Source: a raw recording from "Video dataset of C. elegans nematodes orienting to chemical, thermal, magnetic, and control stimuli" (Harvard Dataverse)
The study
The authors filmed groups of wild-type adult C. elegans on agar in chemical, thermal or magnetic gradients and in matching controls, to compare behavioural strategies by tracking animal centroids.

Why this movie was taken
It is one of several repeats of the control for the chemotaxis and thermotaxis assays, with no stimulus applied. Nominally 20-30 wild-type (N2) day-1 adults were placed together in a droplet at the centre of a 10 cm square of agar; they can crawl away only once it is absorbed, at an unrecorded time. USB microscope, greyscale, no fluorescent marker: worms are small bright curves that merge when clumped and may leave or re-enter the view. Only the central ~36 mm is seen, roughly 56 µm/pixel (inferred). 360 frames, 5 s apart, 0 to 29 min 55 s (inferred; no printed clock). Body undulations are not resolved. Background subtraction and dimming of static features also dim worms that stay put for nearly the whole movie and leave dark halos around clumps. Fixed lines, dark dots and crosses are taken to be plate features, reflections or pen marks of unknown meaning.

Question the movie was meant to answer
Without an applied stimulus, whether, when and in which directions do the worms move from the centre, and how are they distributed over time?

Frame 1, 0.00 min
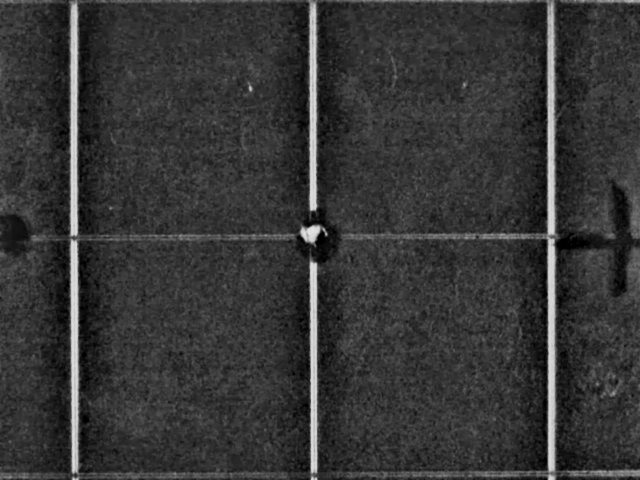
Some 20-30 young adult hermaphrodites, each about 1 mm long, are the moving parts here. In *C. elegans*, alternating dorsal and ventral contraction of body-wall muscle, driven by cholinergic and GABAergic motor neurons, sends bends along the body that push against agar. Sensory neurons such as AWC, ASE and AFD feed interneurons that set the rate of reversals and turns, so a chemical or thermal gradient can bias an otherwise wandering path. After removal from food, worms elsewhere first search locally with frequent turns, then make longer runs over tens of minutes. With no gradient applied, this control asks what dispersal that circuitry produces by itself, and whether crowding, release from liquid or unintended cues give it a direction.

The population is still gathered at the release point: the worms merge into one compact mass little more than a body length across, so they cannot be counted. One slender, curved body projects from its edge, probably a worm at the margin of the droplet, where surface tension would hold swimming animals until the liquid soaks in. The dark surround may be partly processing, so it cannot show whether liquid remains. No departure is established yet; a small bright speck away from the clump could be a stray worm or debris.

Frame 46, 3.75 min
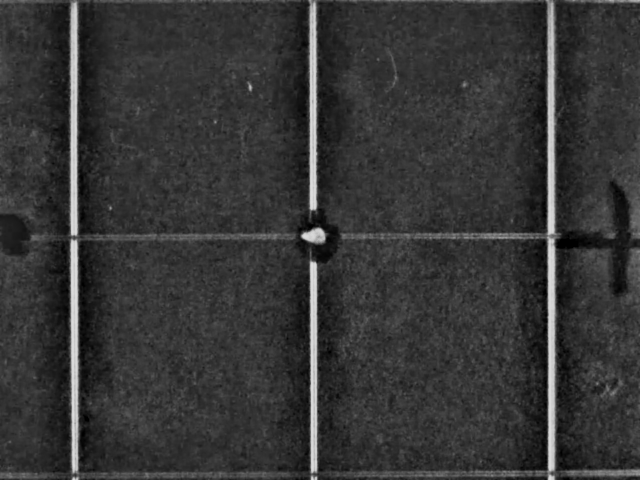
The worms are active but still confined: over nearly four minutes none visibly leaves the release point. Their shared mass keeps changing outline, with slender bodies or body parts poking out from different sides and drawing back, and it is now a smooth teardrop still little more than a body length wide. This repeated reshaping argues against paralysed animals. Probably body-wall muscle is driving swimming bends while surface tension at the droplet's edge pulls each worm back, so motor output yields no net travel. Swimming worms elsewhere bend about twice a second, too fast to follow here.

Mutual entanglement could also hold them. Social clumping is less likely, because N2 carries a high-activity form of the neuropeptide receptor NPR-1 that suppresses aggregation. The teardrop's point is no evidence of directional preference, since earlier protrusions faced other ways. The bright speck noted before has not moved, so it is probably debris rather than a crawling stray.

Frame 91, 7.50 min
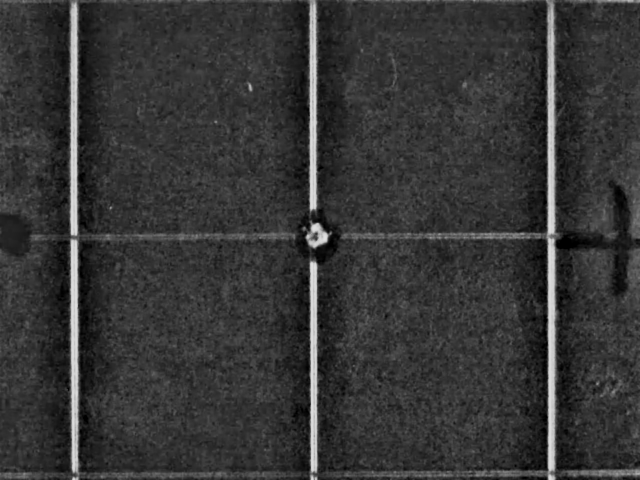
The worms are still held at the release point, but their packing is loosening. From the teardrop, the mass becomes forked, then lumpy, and by about 5.7 minutes the bodies lie in a ring around a darker centre. The ring later opens on one side and reshapes, so worms are still shifting within it. It is now roughly one and a half body lengths across, and small projections stick out on opposite sides. None extends into a track across the agar, so no departure is established.

A ring is what I would expect if swimming worms push outward and collect where a shrinking droplet's edge stops them, which favours liquid confinement over simple entanglement. The looser packing may mean the liquid is thinning, though the droplet itself cannot be seen. The dark centre may also be exaggerated, because processing dims worms that stay put. Projections on opposite sides still give no directional bias.

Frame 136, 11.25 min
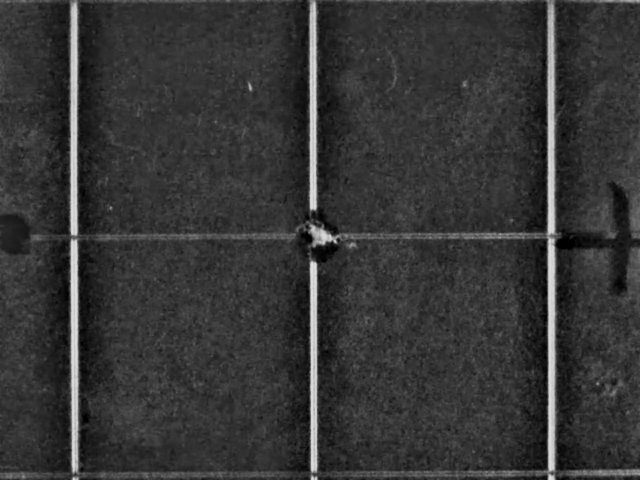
The first worms are now getting past the edge that held them, so confinement is failing, though most animals remain at the release point. The ring fills in by about 8.2 minutes and the mass becomes branched and angular. By about 9.6 minutes one body is out at the rim of the dark surround; it creeps along that rim and lies clear of the clump, curved, at 10 minutes. From about 10.4 minutes a fainter body also lies just outside the opposite side, nearly 2 mm from the centre, and is lost after about 11.1. At 11.25 minutes a faint body, the first worm or another, lies about 2 mm out on the original side, while slender, looped bodies fan out opposite it.

Probably the droplet has soaked in enough for bodies to grip the agar and switch from swimming to crawling, which elsewhere involves slower, shorter bending waves and has been attributed partly to dopamine and serotonin (PMC9637769). Crawling worms elsewhere cover roughly 0.1–0.2 mm per second, so a straight run would have gone several millimetres by now. Staying this close, and sliding along the rim rather than outward, suggests a remaining wet film, turning or reversals. With bodies getting out on opposite sides, there is no preferred direction.

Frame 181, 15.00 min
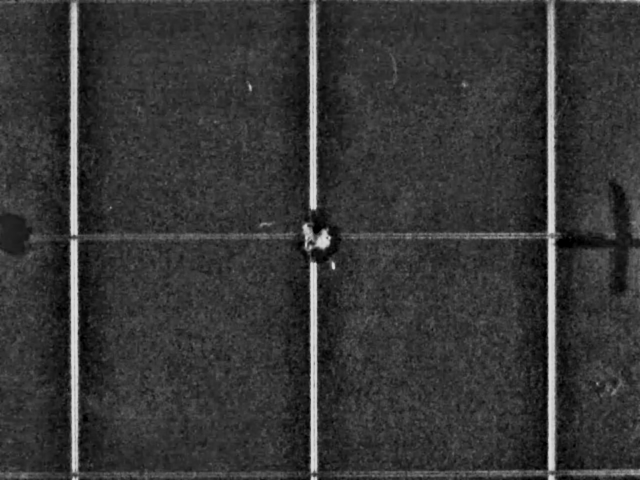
The edge around the release point is now leaky, and the first real crawl away from it ends in a return. The outlying worm from the last note is nearer the clump at 11.8 minutes and no longer separate at 12.5, so it most likely rejoined the group. From 13.75 minutes bodies extend on the opposite side, and after 14.0 one of them crawls outward, passing 3 mm by 14.3 and reaching about 4.6 mm by 14.75. It then turns back and by 15.00 is less than 3 mm out, having come inward at roughly 0.1 mm per second. Another worm lies about 2 mm out on a different side, while the main mass has split into two joined lobes.

Such a trip needs grip on firm agar, so patchy wet film probably lets some worms crawl while capillary forces hold the rest. The turn at 4.6 mm lies well beyond the droplet's likely reach, so residual liquid is an unlikely cause there. A reversal or sharp turn, which in other work is driven by command interneurons such as AVA and is frequent soon after food removal, fits better. Excursions on differing sides argue against a shared directional cue, though they are few.

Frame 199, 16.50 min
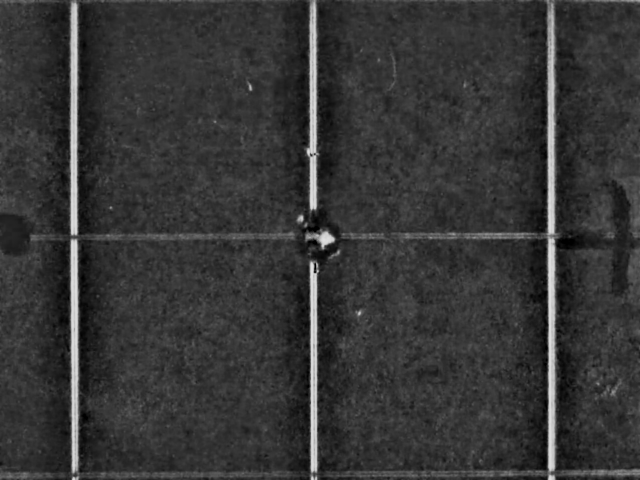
Crawling now takes several worms clear of the release point at once, though most animals remain clumped and some crawlers already come back. The nearer outlier from 15 minutes continues outward to about 5 mm by 16.0, then turns and travels sideways at about that distance. A second worm emerges on a different side by 15.5 and arcs around to nearly 5 mm out, covering 1.4-2.1 mm per 15 seconds on its faster steps. That is around 0.1 mm per second, the crawling range seen elsewhere, so these bodies probably grip agar beyond the wet film.

A third worm leaves on a further side by about 15.6, gets nearly 4 mm out by 15.9, then curves back and reaches the clump's margin by about 16.2. The other earlier outlier probably also moves in and lingers beside the clump. Curved runs and sharp changes of heading fit local search with unsteered turns, though sensory drive cannot be seen. Exits in several directions still show no shared bias. New bodies at the edge suggest piecemeal release as liquid retreats.

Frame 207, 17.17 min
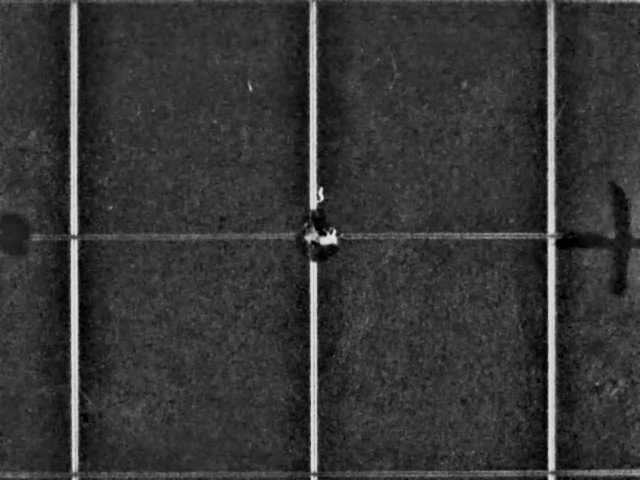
The two far crawlers have both turned back toward the release point, so even runs of nearly 5 mm are not yet departures. One, nearly 5 mm out, barely moves at first, then heads inward at roughly 0.15-0.2 mm per second. It reaches the clump's margin by 16.92 minutes and has most likely merged by 17.09. The other lingers at a similar distance on a different side until 16.92, moves inward almost 2 mm by 17.09, then slows about 2.5 mm from the centre. Bodies along the clump's edge also disappear by 16.75, probably into the mass, which keeps changing shape.

These returns exceed most backward reversals, so each worm probably turned and ran forward, as in local search after food removal. Two more homeward runs from different sides could be chance, but they could also reflect an unintended cue at the centre, such as moisture or material from other worms. Surface tension is unlikely to pull from millimetres away.

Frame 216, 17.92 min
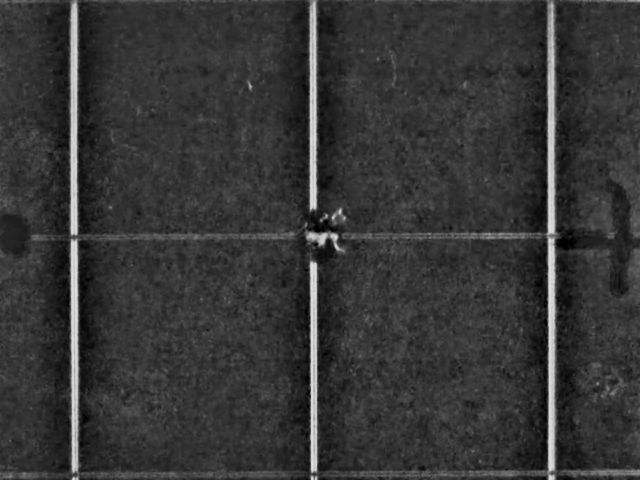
The last far crawler has come home too, so by 17.92 minutes no worm is distinguishable more than about 2 mm from the release point. It barely advances until 17.5 minutes, then probably moves inward faster, reaching the clump's surround by about 17.84, though its identity becomes uncertain as bodies crowd together.

Meanwhile a worm leaves a different side around 17.4, curves round rather than heading outward, and meets faint bodies near the returning worm. They form a loop by 17.92; its outline looks too long for one 1 mm animal, so two touching worms fit better than a single tight omega turn. Another body stretches from the clump but stays attached.

Repeated returns from several sides now make a central influence more plausible, but local search with frequent turns and residual moisture could each produce them. Worms can grip the agar and exit, yet turning and rejoining still cancel net dispersal, and no shared outward direction appears.

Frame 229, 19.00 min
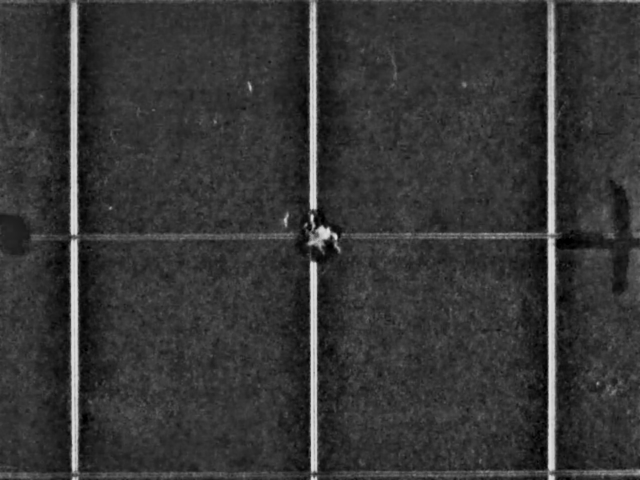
One worm shows again that crawling ability is not limiting: it leaves the loop but circles the group instead of escaping. Probably the same animal is about 2 mm out at 18.09 minutes and 3 mm at 18.25, then sweeps past the release point to another side by 18.50, at about 0.15 mm per second. It then slows to a few hundredths of a millimetre per second, changing posture and creeping to nearly 2 mm from the centre by 19.00. Surface tension is an unlikely cause of so long an arc. A steady bias in head bending, which head motor neurons such as SMD help control in other work, could produce it, as could steering by moisture or material from the other worms. The slowdown could be brief reversals, a pause or turning, unresolved at this sampling.

The loop gives way to only one distinguishable outlier, so any second worm probably rejoined the clump. There, projecting bodies keep shifting and the mass becomes star-shaped, so the rest are active but not dispersing.

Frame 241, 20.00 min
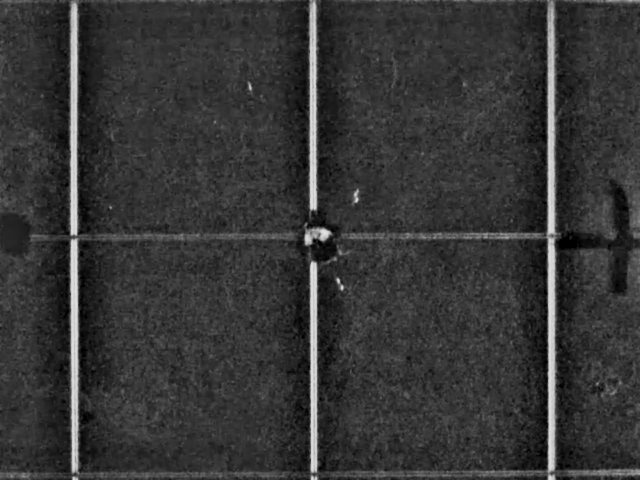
Release is now overlapping: several worms are outside at once, and two projecting bodies become detached crawlers by 19.84 minutes. By 20.00 each is about 3 mm out, with headings more than 90° apart and recent speeds near 0.1 mm per second. Probably more of the surrounding agar now grips well as liquid soaks in, so bodies at the edge pull free more readily.

Release is still not dispersal. A third worm is about 3.5 mm out on another side by 19.50, stays there compactly bent, then heads back and is probably the faint body beside the clump at 20.00. That fits a pause with reorientation, as in local search. The earlier circler lingers, then speeds up around the opposite side to nearly 3 mm before curving in to the clump's margin by about 19.9, so it too appears to come back.

The remaining clump is now a smaller arc beside a dark, apparently vacated area, though tighter packing could also shrink it. Diverging exits still argue against one shared heading.

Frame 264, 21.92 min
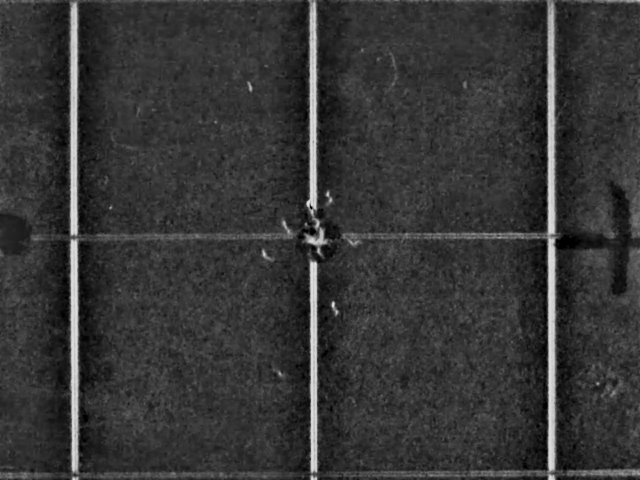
The group is now releasing animals in numbers, and one worm makes the longest excursion yet, though most stay close. By 21.92 minutes at least six bodies lie outside the clump on several sides, five of them about 2-4 mm out. The remaining mass has broken into strands with individual bodies visible, as expected if liquid retreat has weakened capillary hold, although the dark halo cannot confirm that.

The far worm is nearly 4 mm out at 21.00, then holds about 0.17 mm per second along a curving path. It slows to about 0.1 mm per second as it nears 8 mm. This fits a run with few turns, with reversal circuits engaged less often, but those circuits are unseen and earlier far crawlers came back.

Local search continues too. One of the 20.00 crawlers reaches about 5 mm, then turns back to within about 2 mm by 21.25, and another worm lingers near 4 mm from 21.25. A return tendency and outward release coexist, with no shared heading.

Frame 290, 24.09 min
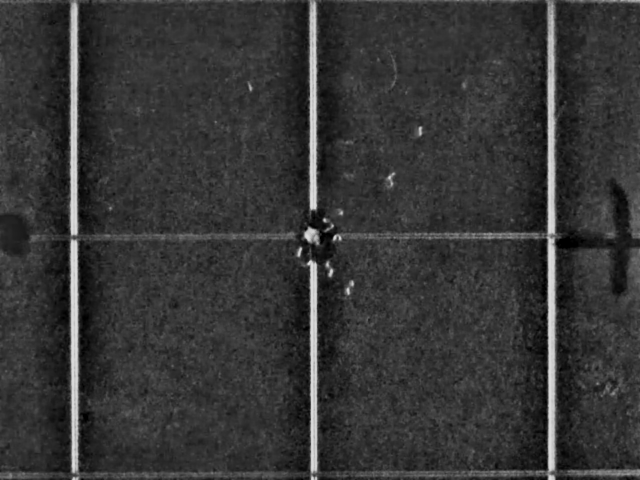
Release is outpacing rejoining, and the longest excursions now either end in turns or carry on far out. By 24.09 minutes about nine bodies are separable, most within 3-5 mm on several sides, around a compact mass only about one body length wide. More worms have probably gained traction as liquid recedes, though tight packing hides how many remain.

Last note's 8 mm traveller does turn back: it curves round and runs inward, mostly at about 0.15 mm per second, and is within 4 mm by 22.67. On another side, two worms converge on one bearing. The leader arrives by a wide arc around the clump, the other from a different flank, and from about 22.9 the second follows a few millimetres behind. By 23.34 they are 10-11 mm out, the farthest yet. They linger about a body length or two apart; then one comes in to about 8 mm by 24.09 while the other apparently runs on to about 13 mm by 24.0 and becomes faint. A body at about 5 mm is a newer leaver, which curved round from another side of the clump.

Longer runs broken by reorientation suggest local search is widening. The pair's shared bearing could be chance or contact with a worm-laid trail; two animals cannot establish direction.

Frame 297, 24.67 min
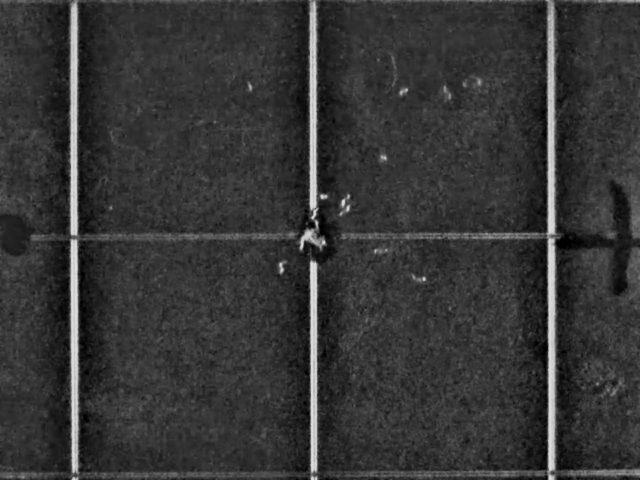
Longer runs are now carrying worms outward faster than turns bring them back, and the farthest travellers occupy one broad sector. The worm near 8 mm lingers until about 24.3 minutes, then resumes outward to about 11 mm, so its earlier return was only a temporary reorientation. Another, probably its partner, appears nearly 15 mm out, then comes back to about 12 mm. A third seems to cover 5 to nearly 10 mm in 25 seconds, about 0.2 mm per second on average. That fits vigorous crawling on firmer agar with reversal circuits engaged less often, though both are inferred.

Elsewhere one worm reaches about 6 mm, while others turn back toward the centre. About ten bodies are separable, and the clump opens into an arch with a trailing strand, suggesting further release.

The clustering weakens my earlier view that exits lack direction. Worm-laid trails, an unintended plate cue or chance could explain it, but three interacting animals cannot separate these.

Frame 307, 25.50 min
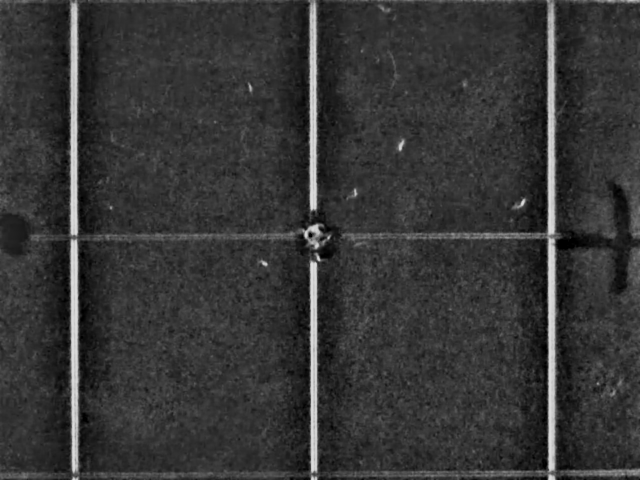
Dispersal now reaches the edge of the view, while the worms nearer the centre still turn back and regroup. The three farthest animals apparently run almost in parallel, about 3 mm in 15 seconds (0.2 mm per second), reaching 12-13 mm by 24.92 minutes. By 25.09 only one is clear, so the others have probably left the view; one faint body remains at its margin at 25.50. A fourth worm turns from another side, then crosses from roughly 6 to nearly 12 mm at about 0.2 mm per second. Such fast, persistent runs suggest that firm traction and fewer reversals now favour ranging.

Others do not join them: one probably lingers near 7 mm, another on the opposite side stays about 3 mm out, and several close to the clump disappear by 25.09, most likely rejoining as it rounds into a ring.

The trio's parallel course strengthens a trail or shared cue, but the fourth ends at a bearing over 50° away, so no single heading emerges.

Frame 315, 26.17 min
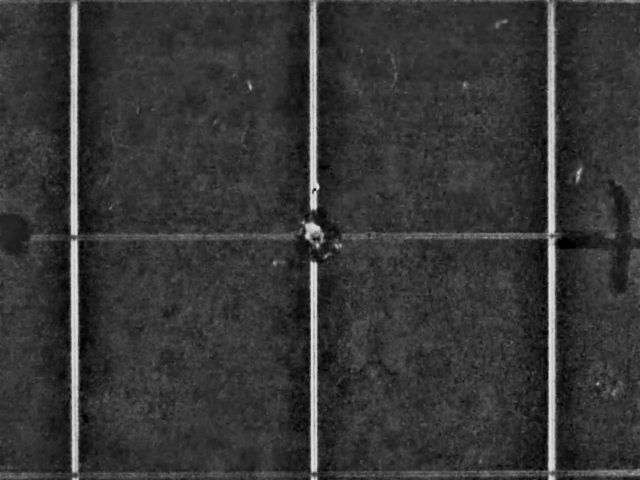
Wide-ranging worms now turn back too, so leaving the view is not permanent departure. The fast fourth worm runs on past 13 mm and is probably the faint body about 16 mm out at 25.92 minutes. It then bends inward and sideways at roughly 0.2 mm per second. Another worm enters at the view's edge by 25.92 and heads inward to about 16 mm by 26.17. It could be one of the earlier leavers, but its identity is lost.

Nearer the centre, the worm that lingered at 7 mm comes in near 0.15 mm per second and is probably the one under 3 mm by 26.17. A second worm comes from 3 mm to the clump's margin and stays there. A third bends in place 3-4 mm out before I lose it.

Keeping speed while changing heading fits sparse reorientations between long runs rather than fatigue. Repeated homecomings keep residual moisture or worm-derived cues at the centre plausible, though unsteered turns could produce some. The compact clump remains active, and no shared heading emerges.

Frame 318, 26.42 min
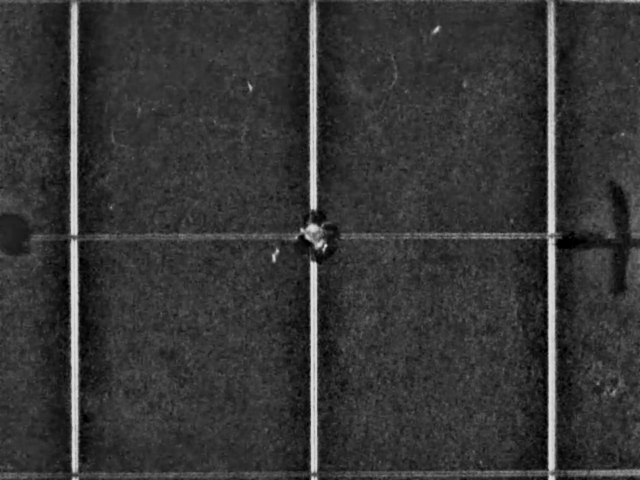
The population remains split: far worms keep ranging while those near the release point are drawn back together. The worm that was about 15 mm out has stopped heading inward. It now curves outward at roughly 0.24 mm per second to about 18 mm, where it is faint and close to leaving the view. The other, about 16 mm out on a nearby bearing, keeps a fairly straight sideways course at similar speed, which brings it to about 13 mm. The two headings are nearly opposite, so these worms share a region but not a direction, as expected of unsteered, persistent runs with reversal circuits probably little engaged.

Near the centre, a worm probably approaches from over 2 mm away and is lost into the clump by 26.34 minutes. Bodies at the mass's margin join a thick lobe extending from it. Another worm stays 2.5-3 mm out, bending without net travel, which fits reorientation. With no new departure visible, regrouping currently outweighs release; moisture or worm-derived cues could contribute.

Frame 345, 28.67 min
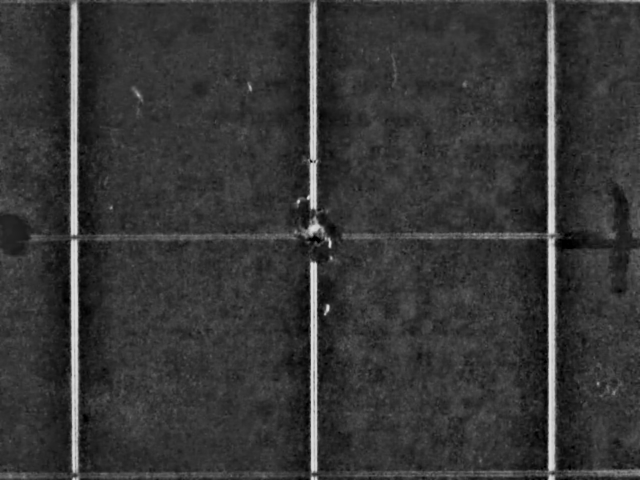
Release has resumed after the regrouping in my last note, and it now comes as a pulse on several sides at once. The last far worm is lost by 26.84 minutes, and the bodies beside the clump have mostly merged or gone by 27.50. By 28.34, five worms surround the mass at about 2-4 mm. By 28.67 both bodies on one side are gone: each moves inward over the preceding seconds and has most likely rejoined. Meanwhile a fresh body pulls out of the clump between them after 28.33 and is already about 4 mm out, at 0.15-0.2 mm per second.

One animal makes a sustained run. It leaves the clump's margin at about 27.25, is nearly 3 mm out by 27.33 and 4.5 mm by 27.50, and reaches nearly 13 mm at 0.1-0.2 mm per second. After an initial bend its heading changes little, as expected when reversals are suppressed. Its bearing is about 80° from that of the last far worm, weakening a common cue.

The mass opens into strands around a dark gap, so liquid hold is probably weak by now. Exit and re-entry within seconds of each other, and short loops near the centre, fit continued local search, perhaps with moisture or worm-derived cues.

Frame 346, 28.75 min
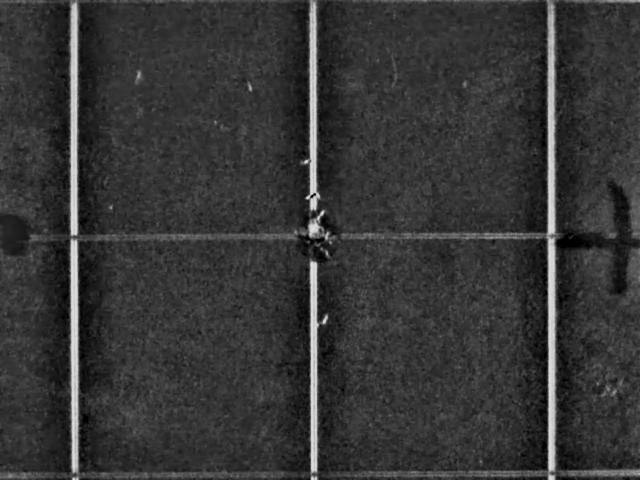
Outward crawling continues on two sides, while worms nearer the centre move across or around it, so the release pulse is still under way over these five seconds. The long-distance runner covers about 0.9 mm, reaching just over 13 mm at nearly 0.2 mm per second. Its body and path have turned away from a purely radial course, which fits a gentle curve in forward crawling rather than a reversal. On another side, a worm advances from about 4.3 to nearly 5 mm at roughly 0.13 mm per second, while a third, about 4 mm out, shifts mainly sideways.

The bent worm about 2 mm out also moves sideways, without clear radial gain. In the clump, the strands draw into a fuller lobe, yet slender bodies extend from different sides. This rapid repacking shows active worms with some freedom to move. Weak residual adhesion, contact or local search could keep them together. Headings remain divergent, with no shared direction.

